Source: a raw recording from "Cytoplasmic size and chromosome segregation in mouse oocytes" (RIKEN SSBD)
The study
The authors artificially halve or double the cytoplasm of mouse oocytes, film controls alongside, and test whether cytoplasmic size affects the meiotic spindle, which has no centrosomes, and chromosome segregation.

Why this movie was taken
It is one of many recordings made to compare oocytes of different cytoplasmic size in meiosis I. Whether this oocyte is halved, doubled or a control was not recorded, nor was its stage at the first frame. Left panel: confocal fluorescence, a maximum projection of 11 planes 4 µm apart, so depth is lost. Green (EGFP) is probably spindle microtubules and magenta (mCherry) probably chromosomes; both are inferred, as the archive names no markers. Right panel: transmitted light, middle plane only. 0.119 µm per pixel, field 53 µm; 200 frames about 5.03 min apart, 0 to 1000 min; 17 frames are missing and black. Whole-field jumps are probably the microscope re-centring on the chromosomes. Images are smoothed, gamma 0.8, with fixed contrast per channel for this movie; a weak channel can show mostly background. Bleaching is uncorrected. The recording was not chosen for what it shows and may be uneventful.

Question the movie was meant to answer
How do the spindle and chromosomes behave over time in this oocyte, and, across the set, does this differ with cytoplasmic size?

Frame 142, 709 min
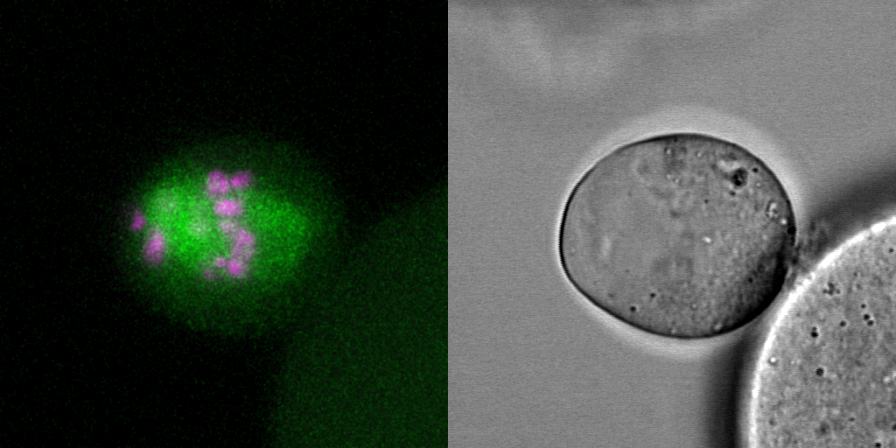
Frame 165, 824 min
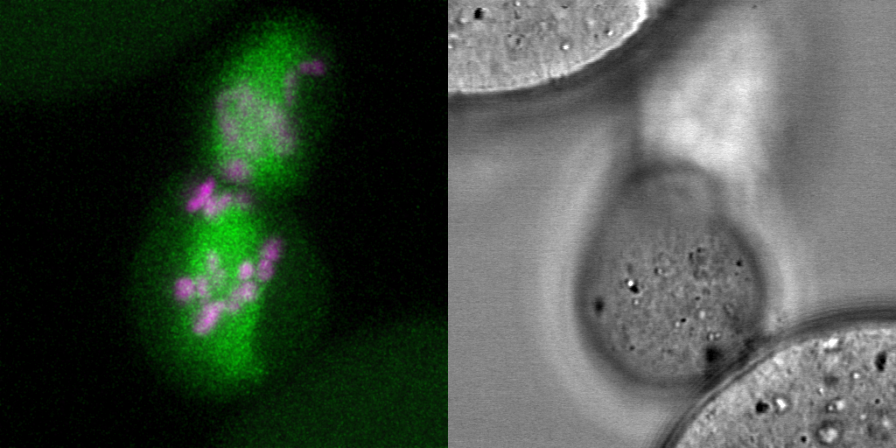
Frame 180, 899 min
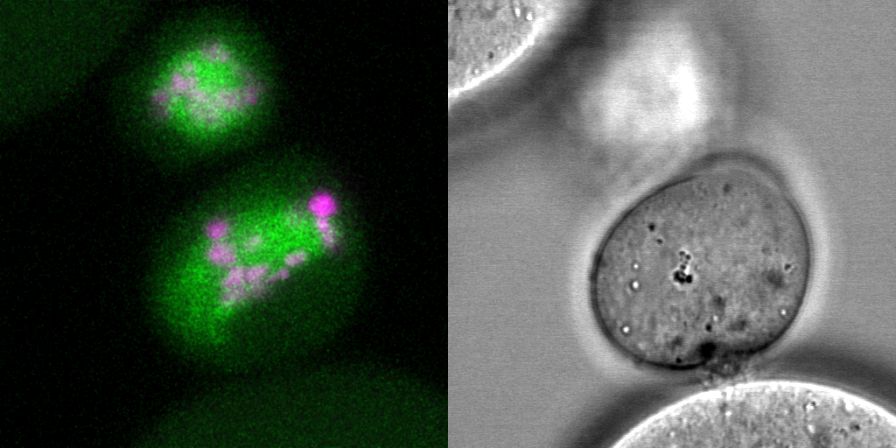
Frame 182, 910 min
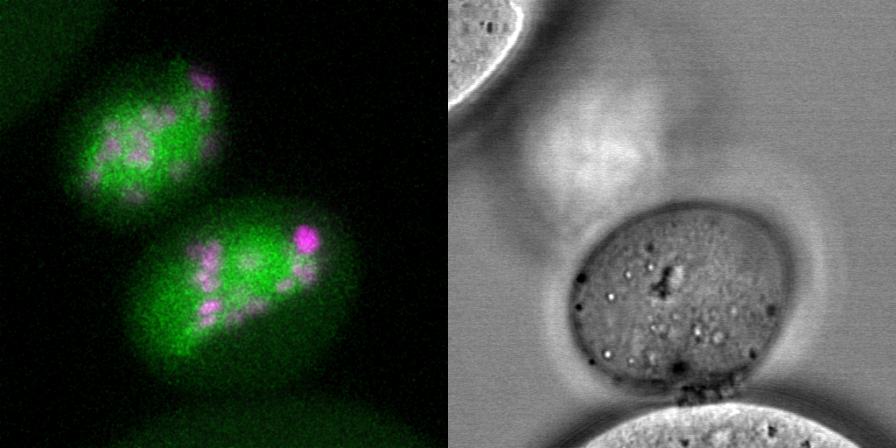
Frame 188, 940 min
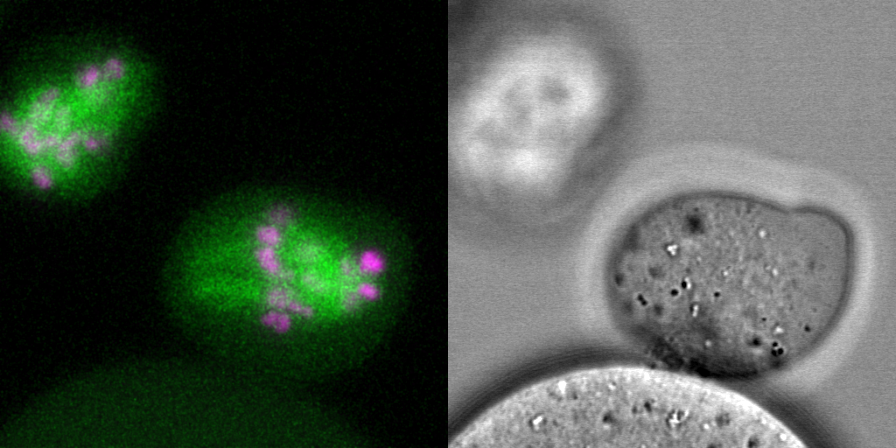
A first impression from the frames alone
A recurrent notched cortical bulge forms over the few stranded chromosomes, not over the main plate. Seen: the outline bulges over this pole at 663-668 min and repeatedly from about 739 min, with a notch on one or both sides (739, 769, 799 and 940 min). It follows the pole as the spindle turns, stands above granule-poor cytoplasm and never becomes a furrow. Established: in meiosis II oocytes, chromatin close to the cortex induces an actin cap edged by myosin through Ran-GTP. Inference: a few chromosomes may suffice to start this programme in a polar body, like a stalled attempt at another extrusion. Pushing by the spindle pole is the rival.

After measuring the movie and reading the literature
Polar body bulges over its stray chromosomes
In one mouse polar body, the surface bulged with a small notch beside the spindle end holding a few stray chromosomes in 14 of 14 clear frames over about 85 minutes, and never beside the empty end, but the movie cannot show whether the chromosomes or the spindle cause it.

The cause cannot be tested here: nothing marks actin, myosin or Ran, no drug was used, and the effect was seen in one cell and none of the three other movies.

After meiosis I this oocyte's first polar body builds its own bipolar spindle. Most chromosomes gather on a plate, but a few stay at one pole near the membrane for about five hours. The reader claimed that the membrane repeatedly bulges over this pole.

The bulge is real. I traced the outline in the single-plane transmitted-light image, so projection cannot create it. In frames 147-164 a notch flanks the stranded pole in 14 of 14 usable frames and the bare pole in none; comparing only positions visible at both ends, 9 against 0. Earlier it is weak: frames 128-138 give 6 of 11 against 1, but only 4 against 1 when matched. Later frames are mostly defocused and not clear-cut (4/4 against 2/4; 14/18 against 7/18 with poor frames). Over all 45 sharp frames it is 26 against 3, and rotating all frames together matches this only within 10 degrees of the true pole. The pole swings round the cell more than the contact does, and by eye the bulge goes with it. Notches are shallow, change sides and never furrow. When the spindle shortens and the cluster rejoins the rest (frames 194-200) they nearly vanish, 1 of 6.

Why there? In eggs, chromatin near the cortex induces an actin cap through Ran-GTP, even without microtubules, and the cap can protrude. Active Cdc42 stays enriched in the first polar body cortex, so the response may persist. That is my best guess, at about 38%.

Much speaks against certainty. In L44 a polar body has chromosomes 0.3-5.7 um from its cortex, yet notches in only 4 of 16 frames; its spindle is disorganised and it soon dies, so it may mean that a spindle is needed, or that the cell was failing. In the main movie the stranded spindle tip is about 1 um nearer the membrane in frames 147-164, so pushing is credible. Switching notches and a clear cap with an internal line in frame 181 suit blebbing. Protrusion in eggs usually accompanies anaphase, which is not seen here.

The source abstract does not mention it; the paper was not found. Ten searches found no such bulge in a polar body. The nearest paper opened, PMC3690527, establishes the principle; only the setting would be new. F-actin and myosin imaging, nocodazole and minute-scale sampling in several polar bodies would decide.

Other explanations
1. Pushing by the spindle pole or the chromosomes on it: about 27%. For: spindle about 21 um in a 29-30 um cell; stranded tip about 1 um closer in frames 147-164; bulge fades when the spindle shortens to 13.6 um; L44 has near-cortex chromatin, no good spindle and no bulge. Against: in frames 128-138 the gaps are near equal (4.1 vs 4.6 um) yet notches are 6/11 vs 1/11, though this difference is weak (4 vs 1 matched); the bulge is wider than the spindle tip in several frames.
2. Blebbing of cortex locally weakened near chromosomes: about 22%. For: clear granule-poor cap, internal line in frame 181, notch side switching within 5 min. Against: 5-min sampling cannot resolve bleb growth and retraction. It may share the chromatin cue.
3. Nonspecific shape change of a failing polar body, or position opposite the contact: about 11%. For: neighbouring polar body also lobed; one cell; late frames 14/18 vs 7/18 are not clear-cut. Against: rotation tests; the bulge follows the pole.
4. Focus or tracing artefact: about 2%; the bulge is plain by eye in sharp frames. The outline comes from a single unprojected plane, so the projection cannot create it. The projection can make chromosomes look nearer or further from the membrane than they are, and the single plane may miss a notch, which could produce the apparent side switching.

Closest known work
PMC3690527 (opened in passages), nearest: Cdc42-GTP, N-WASP and F-actin caps over meiotic chromosomes by Ran-GTP; nocodazole-formed chromosome clusters still induce Cdc42-GTP caps; Cdc42-GTP stays enriched in the first polar body cortex. Left as new: a recurrent shallow bulge over a few stranded chromosomes in a polar body with its own spindle, not described in the passages read.
PMC3179692 (opened): DNA beads or chromosomes induce an actin cap with myosin II ring; the cap protrudes after activation, even with nocodazole. Differs: egg, after activation.
PMC8448345 (opened in passages): protrusions over each DNA cluster at anaphase II, one later collapses; states dose- and distance-dependent polarisation. Differs: anaphase in the egg, whole chromatid sets.
PMC6395754, PMC8490981, PMC7401816 (not opened; search results): metaphase cortical tension and polar relaxation, leads for the bleb rival.
PMC7253481 (opened in passages): author list includes Kyogoku and Kitajima; uses EGFP-Map4 and H2B-mCherry, in line with the inferred markers.

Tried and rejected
Segmenting by green cytosol alone was replaced by transmitted-light outlines because green is a projection. Automatic contact angles jumped to other oocytes and were replaced by hand-interpolated ones. Convex-hull depth was not the test because contact and defocus dominate it. L24 tracing failed through defocus and contact and is not used as a negative. Frames 165-174 and most of 176-193 were excluded for defocus; including them gives 43/71 vs 9/71. Weakening results: the 128-138 difference shrinks at a stricter threshold and with matched positions; late frames are not clear-cut; L44 shows chromatin near cortex with few notches. The neighbouring polar body could not be scored.

